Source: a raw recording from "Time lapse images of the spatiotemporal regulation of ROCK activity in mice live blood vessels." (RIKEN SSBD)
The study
Subcutaneous arterioles of living mice were imaged by two-photon microscopy before and after focal laser ablation, a model of vasospasm. Mice expressed FRET biosensors for ROCK, ERK or PKA, or a smooth-muscle calcium sensor; some were given drugs.

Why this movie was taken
It is one of several ERK-sensor ablation recordings in the collection; no drug is listed. One optical plane, field 145 x 36 µm, 0.284 µm/pixel. Top: grey, total sensor fluorescence (structure, not activity); blue, second-harmonic signal of collagen or striated muscle (inferred). Bottom: FRET/CFP ratio relative to baseline, blue 0.8 through green 1.05 to red 1.3 (higher = more ERK activity), dimmed where signal is weak, grey where a detector saturated. 39 frames, 5.01 s apart, 0 to 188 s. Frames 1-10 are baseline; 11-14 are black, without images; ablation is inferred to fall in this pause; imaging resumes at frame 15 (68 s). The sensor is not specific to smooth muscle. Ratios are uncalibrated, unreliable in burned tissue and flowing blood, and sensitive to focus. Motion and focus are uncorrected. Oblique lumen streaks are probably moving blood cells.

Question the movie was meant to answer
Do the vessel's shape and the ERK sensor ratio differ before and after focal ablation and, if so, where and when?

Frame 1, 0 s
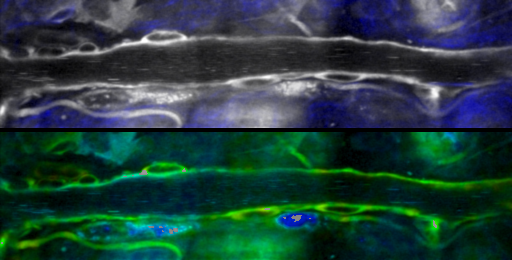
The vessel is a subcutaneous arteriole cut lengthwise, relaxed and open at baseline, with a lumen about 9 to 13 µm wide along its length. Its thin, sensor-bearing wall should comprise endothelium lining the lumen and smooth muscle wrapped around it, though one plane barely separates them. Cells bulge outward from the wall around dark, elongated centres, probably nuclei that exclude a cytoplasmic sensor. Short streaks in the lumen suggest moving blood.

In arterioles generally, calcium activates myosin light-chain kinase while ROCK restrains myosin phosphatase, and together they set smooth-muscle tone. ERK acts more slowly, downstream of receptors through Ras, Raf and MEK. Injury can activate it within minutes, and it may modulate contraction. Focal ablation will test whether damage narrows the vessel and whether ERK activity changes with it, near the wound or along the wall.

For now the wall ratio sits mostly near or slightly above the reference value, patchy but without any focus of activation. The granular cells beside the wall are bright yet read very low and partly saturate the detector. They are probably perivascular macrophages or mast cells whose autofluorescence distorts the ratio, so their values are not safe evidence of low ERK activity. Collagen probably supplies much of the surrounding second-harmonic signal.

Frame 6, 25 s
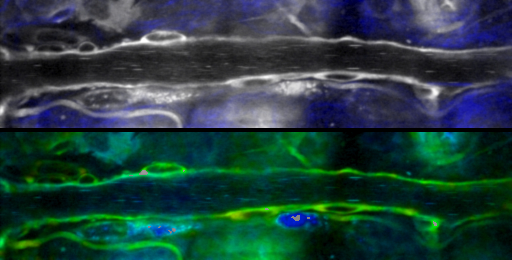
The arteriole holds a steady resting tone: both wall outlines and the bulging cells keep their places, and the lumen stays as wide as at the start. Smooth-muscle contraction and relaxation are therefore probably in balance, with no sign of slow vasomotion, the rhythmic swings in diameter seen in many arterioles, though 25 s is too short to exclude it. Fresh streaks appear at new positions in the lumen in every frame, so blood is probably still flowing.

ERK activity in the wall is equally steady, but not uniform along the vessel: one half of the wall reads close to the reference, and the half carrying the long, dark-centred cell reads about 6% higher. One stretch beside a bulging cell reads lower than the wall across the lumen. Patterns this fixed fit lasting differences between cells, or local optical and autofluorescence bias, better than ERK pulses, and any later contrast between the two halves must be judged against this one. The small frame-to-frame flicker, about 1%, sets the noise that any response to ablation must exceed, and repeated scanning has not visibly provoked constriction or ERK activation.

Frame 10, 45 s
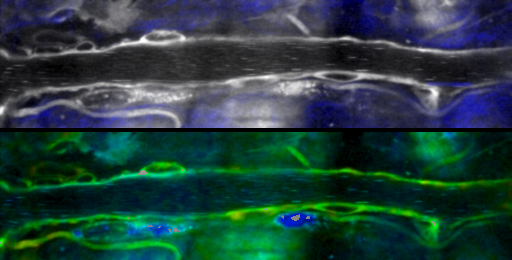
The arteriole ends the recorded baseline as it began it: at 45 s both walls and the bulging cells hold their outlines and the lumen keeps its width. Tone has therefore been steady for the whole pre-ablation period, with no sign that narrowing was already under way. Thin streaks still change position in the lumen from frame to frame, and their number varies without a trend. They fit blood cells passing too fast to be imaged whole, so perfusion probably continues, though this does not give a flow speed.

ERK activity also shows no trend in the wall. A few short wall stretches read 1 to 2% higher at 45 s, while the fibre-like strand outside the vessel is unchanged; shifts this small could come from noise or slight focus changes, so they are not evidence of activation. The granular perivascular cells keep their very low, partly saturated readings, as expected if autofluorescence sets that signal.

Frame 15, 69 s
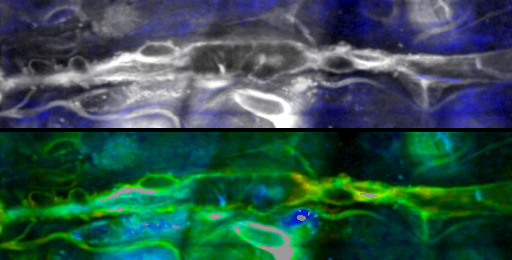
The arteriole has gone into spasm during the pause, most strongly on either side of a central segment that stays partly open. To one side of it the lumen is almost closed; to the other it is pinched shut next to the segment and reduced to a narrow channel beyond. The wall looks thicker and brighter, as expected when shortening smooth muscle bunches up. It has pulled away from neighbours that barely moved, so a focus shift alone cannot explain the narrowing. Onset within about 20 s fits calcium-driven contraction.

The open segment probably holds the wound. For about 20 µm one wall has lost its continuous outline, and within that gap a short curved scar shows in both the sensor and second-harmonic signals. Muscle there may be too damaged to contract, or trapped blood may prop it open. Discrete bodies replace streaks, suggesting slowed or stopped flow. The saturated ring just outside could be burn autofluorescence or a structure shifted into focus.

ERK readings rise in the constricted wall beyond the pinch, most sharply at the open segment's end, where they are about 10% up, and by only a few percent farther along. That half already read higher before injury. The equally constricted opposite half shows no clear rise. Constriction therefore does not track ERK uniformly, and wall movement or optical changes could contribute.

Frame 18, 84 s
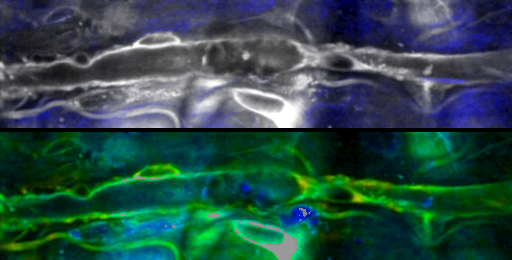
The spasm is giving way on one side of the central segment, while the pinch at its other end persists. At 74 s the nearly closed stretch is still bunched up. By 79 s its far end is opening while folded layers still fill the part nearer the central segment, and by 84 s a continuous lumen joins the two. The thick, bright wall has become a thin, smooth sheet, as expected when smooth muscle lengthens and folds flatten. Opening from the far end inward within about 10 s suggests that blood pressure is pushing into a relaxing vessel, though flow direction is unknown. The reopened lumen lacks streaks and discrete bodies persist in the central segment, so normal flow has probably not resumed.

On the other side, the lumen widens only away from the pinch. ERK readings stay raised at the pinch but ease farther along, whereas the reopened wall shows no clear rise. Changing wall thickness could affect both, so ERK is not shown to sustain constriction.

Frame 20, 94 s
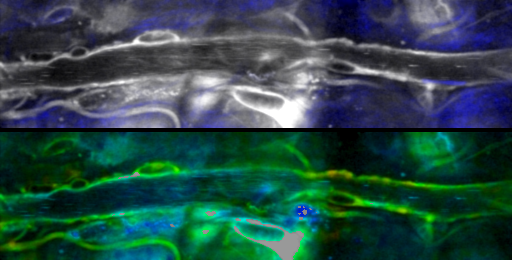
The last block has given way and blood is moving through the whole segment again. At 89 s the pinch is still shut and the bodies behind it are packed in place. By 94 s it is open, the bodies have largely gone, and fine streaks run along the lumen on both sides. This supports stopped flow and mostly loose, trapped blood rather than a firm clot. Opening within 5 s suggests a threshold: as muscle tension falls, pressure can force a closed lumen apart, and widening then gives it more leverage. Beyond the pinch, the bunched wall thins as its muscle lengthens.

Recovery is incomplete. The lumen is only about 6 µm wide at the former pinch, against 9 to 10 µm before injury, and 7 to 8 µm just beyond, so some contraction or wall stiffening remains there. In the central segment bright material beside the scarred wall intrudes on the lumen, probably damaged wall or adherent platelets.

ERK readings stay 4 to 7% above baseline in the wall opposite the dark-centred cell, at and just beyond the former pinch, despite thinning, while the wall carrying that cell reads near baseline. Thickening alone therefore explains the rise less well, and raised ERK evidently does not keep the vessel closed.

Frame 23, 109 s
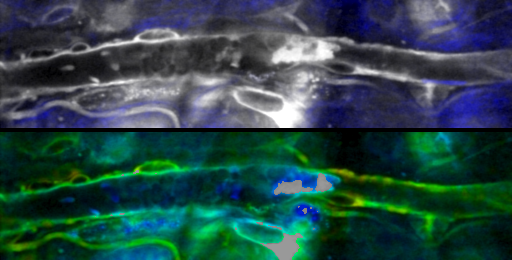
The arteriole loses flow again, this time because a plug fills the lumen, not because the muscle closes it. At 99 s streaks still run through the lumen while bright material gathers at the former pinch, where the vessel is still narrowed. By 104 s a compact mass about 18 µm long nearly fills that gap and the streaks are gone, though both walls stay apart. Dark, rounded cells, probably sensor-free red cells, and a few brighter ones now stand out whole on one side of the plug. Their arrangement differs at 109 s, so this blood creeps or shuffles slowly. The lumen beyond looks nearly empty, so the packed side may be upstream.

The mass is probably a platelet-rich thrombus: restored flow would bring fresh platelets to injured wall, and the adherent material seen at 94 s may have seeded it. Bright bodies amid dark red cells fit this, since in another mouse with broadly expressed fluorescent proteins platelets were bright and red cells almost dark (PMC8037568). A fragment lodging there is also possible. Reopening was therefore only temporary.

The plug's low readings border saturated areas and cannot establish low platelet ERK activity. Wall readings stay raised beyond the plug along the wall opposite the dark-centred cell, but are near baseline far along the vessel, without clear spread.

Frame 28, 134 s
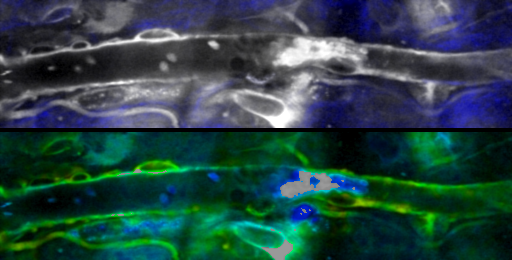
The plug grows, favouring a thrombus built on the injured wall over a lodged fragment. Its near edge stays anchored at the former pinch, while its far edge advances about 8 µm by 134 s as a ragged tail into the emptier lumen. The part saturating the detector enlarges by nearly half, so it is probably gaining platelets rather than merely stretching. A tail trailing this way is consistent with the packed side being upstream.

Blood behind the plug still moves slowly. The packed cells smear and deform at 114 and 119 s, then mostly clear, except for some dark ones against the plug, leaving a few bright bodies about 3 µm across, probably platelets, that change position between frames. Seeping past the plug or drifting back toward a branch could explain the clearing; neither is visible.

The walls show no renewed spasm, but the vessel beyond the plug stays narrower than before injury. ERK readings beyond the plug ease along the wall opposite the dark-centred cell, while on the wall carrying that cell they edge up by 1 to 3%. That is too little, given focus changes, to show that thrombus growth activates ERK.

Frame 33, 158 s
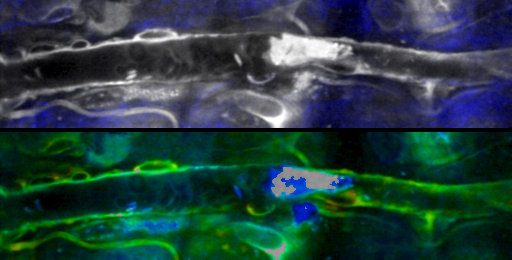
The thrombus leaks, gives way briefly, then appears to reseal. Up to 143 s blood creeps: platelet-sized bodies shift position behind the plug, and a few appear beyond it, supporting seepage past it, while the tail lengthens a little. At 148 s fine streaks fill the lumen behind and run faintly beyond, the plug looks thinner and separated from one wall, and its tail is about 7 µm shorter, so flow may have torn loose platelets away. The streaks slant against the vessel's own slope, as expected for cells moving toward the plug if lines are scanned from that wall inward, which supports the packed side being upstream. By 153 s the streaks have gone, and a denser, more saturated plug again meets that wall, with a blunt face and faintly outlined, curved cells, probably red cells, stacked behind it.

Restored flow probably delivered fresh platelets that rebuilt the plug, much as at 99–104 s, so blockage is cycling without visible renewed spasm. The near edge shifted a few micrometres toward the streaked side during the burst and has partly returned. A slight focus shift could exaggerate this remodelling.

ERK readings along the walls beyond return close to baseline, but stay about 3% above it at the end of the dark-centred cell beside the plug.

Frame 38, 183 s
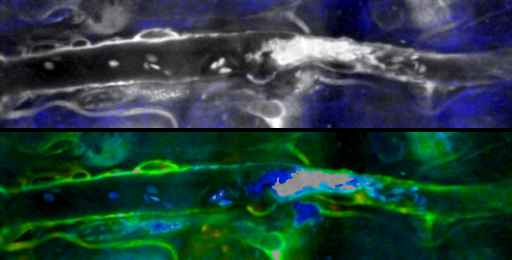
The thrombus goes through another round of leaking and regrowth, and comes out longer at both ends. At 163 s red cells are still stacked behind a blunt plug. At 168 s streaks fill that lumen and faint lines run between the plug and one wall, so blood probably slips around the plug. Most of the trail's lengthening happens in this same frame: a thin tail now reaches about 18 µm farther than at 163 s. The streaks are gone by 173 s, and the tail has loosened into separate, elongated bright bodies. By 183 s it reaches about 20 µm farther than at 158 s, and ragged new material projects several micrometres from the near face.

Because the trail lengthens as flow returns, stretching and shedding of loosely held platelets probably make it. The dense core also covers about a quarter more area by 183 s than at 158 s, which fits delivery of fresh platelets, though a focus shift could add to it. Behind it, red cells clear and mostly bright, probably platelet bodies remain, changing position slowly. Their route out is not visible.

The walls do not constrict again. ERK readings stay slightly raised beside the dark-centred cell and are at baseline along the opposite wall beyond it; overlapping platelet signal makes values near the trail unreliable. On the streaked side one wall has crept up by about 5%, but tissue outside the vessel has also drifted upward, so this is not secure ERK activation.

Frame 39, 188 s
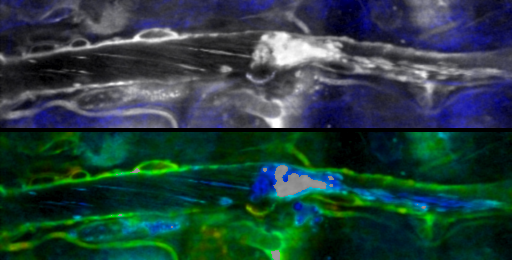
Flow breaks through again and pulls the thrombus downstream. Streaks fill the lumen behind the plug, while the separate bodies beyond it become a lengthwise bundle of strands reaching about 20 µm farther than at 183 s. The bundle hugs one wall and leaves a clear channel beside the other, so blood is probably stretching the loose platelet tail and shedding pieces. This strengthens the case that the streaked side is upstream. The dense core shortens by roughly 7 to 11 µm, mostly at its far end, and its ragged near face becomes a granular clump, through lost platelets, compaction, fresh platelets or a mix. Stretching and shedding under flow are thus the best-supported sources of the trail, as at 168 s.

The walls stay apart and spasm has not returned, but the vessel has not fully relaxed: at and just beyond the former pinch it is still narrower than at baseline, while the upstream lumen is as wide as before or slightly wider. The thrombus therefore still remodels in a residual narrowing at the movie's end.

ERK readings show no clear spread. The end of the dark-centred cell no longer reads above baseline, but platelet strands now cross it, so its activity is unresolved here. ERK readings therefore changed locally after injury, but did not follow the vessel's closing and reopening.

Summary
An arteriole's smooth muscle sets lumen width, and in arterioles generally calcium and ROCK control its tone. This vessel was open, about 9 to 13 µm wide and perfused from 0 to 45 s. By 69 s, after the pause in which ablation is inferred, it had gone into spasm on both sides of a central segment whose scarred, interrupted wall is the probable wound, with flow slowed or stopped. One side reopened by 84 s. The remaining pinch gave way between 89 and 94 s, restoring flow but leaving that stretch narrowed.

Blockage then passed from muscle to blood. From 99 to 104 s a mass, probably platelet-rich thrombus, filled the gap at the former pinch while the walls stayed apart. Bursts of flow at 148, 168 and 188 s alternated with stasis and remodelling of the plug, whose downstream tail was drawn out at 168 s and into strands by 188 s.

ERK readings rose in the wall at the pinch and beyond it, then eased to near baseline, staying about 3% raised at one dark-centred cell until 183 s; overlying platelets obscure it at 188 s.

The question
Partly answered. Shape differs clearly: the open baseline vessel (0–45 s) is severely narrowed on both sides of the central segment at 69 s. By 94 s the upstream side has regained about its baseline width, but the former pinch stays near 6 µm against 9 to 10 µm before, and the lumen just beyond 7 to 8 µm, to the end. Thrombus obstructs the lumen from 104 s.

ERK readings also differ, but less securely. They rise at 69 s on the pinch side, by about 10% at the wound's edge and a few percent beyond. At 94 s they are still 4 to 7% up in one wall after it thins, and return close to baseline by about 158 s. That side already read about 6% higher before injury. The equally constricted opposite side shows no clear rise at 69 s; one of its walls creeps up about 5% by 188 s, when tissue outside the vessel has drifted up too. ERK therefore did not follow constriction. Missing frames hide onset, movement and focus affect the ratio, and one vessel without controls cannot establish causation.

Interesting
1. Full spasm was brief and did not visibly return during thrombosis, although platelets can release constrictors, yet the former pinch never regained its width and the thrombus lodged there. Damaged muscle or opposing dilators could explain the lack of new spasm; lasting contraction, stiffened wall or an off-centre plane could explain the narrowing. The sequence is clear; the causes are guesses. Compare calcium and ROCK sensors with and without platelet depletion.

2. Flow bursts repeatedly accompanied plug remodelling, suggesting cycles of platelet delivery, stretching and shedding. I am fairly confident of the pairing, less of mechanism. Platelet identity is supported by size and brightness: in another fluorescent mouse, platelets are bright and red cells almost dark (PMC8037568). Label platelets and fibrin, image faster in volumes, and block platelet integrin αIIbβ3.

3. ERK readings rose first and most on the probable downstream side, already by 69 s, before the thrombus was visible. Signals released from the wound and carried by blood, or differences between cells, could explain this asymmetry. Confidence is low, because the two sides differed before injury, flow direction is inferred and optical bias remains possible. Repeat with tracked flow, ablation at varied positions, a MEK inhibitor and a phosphorylation-dead sensor.

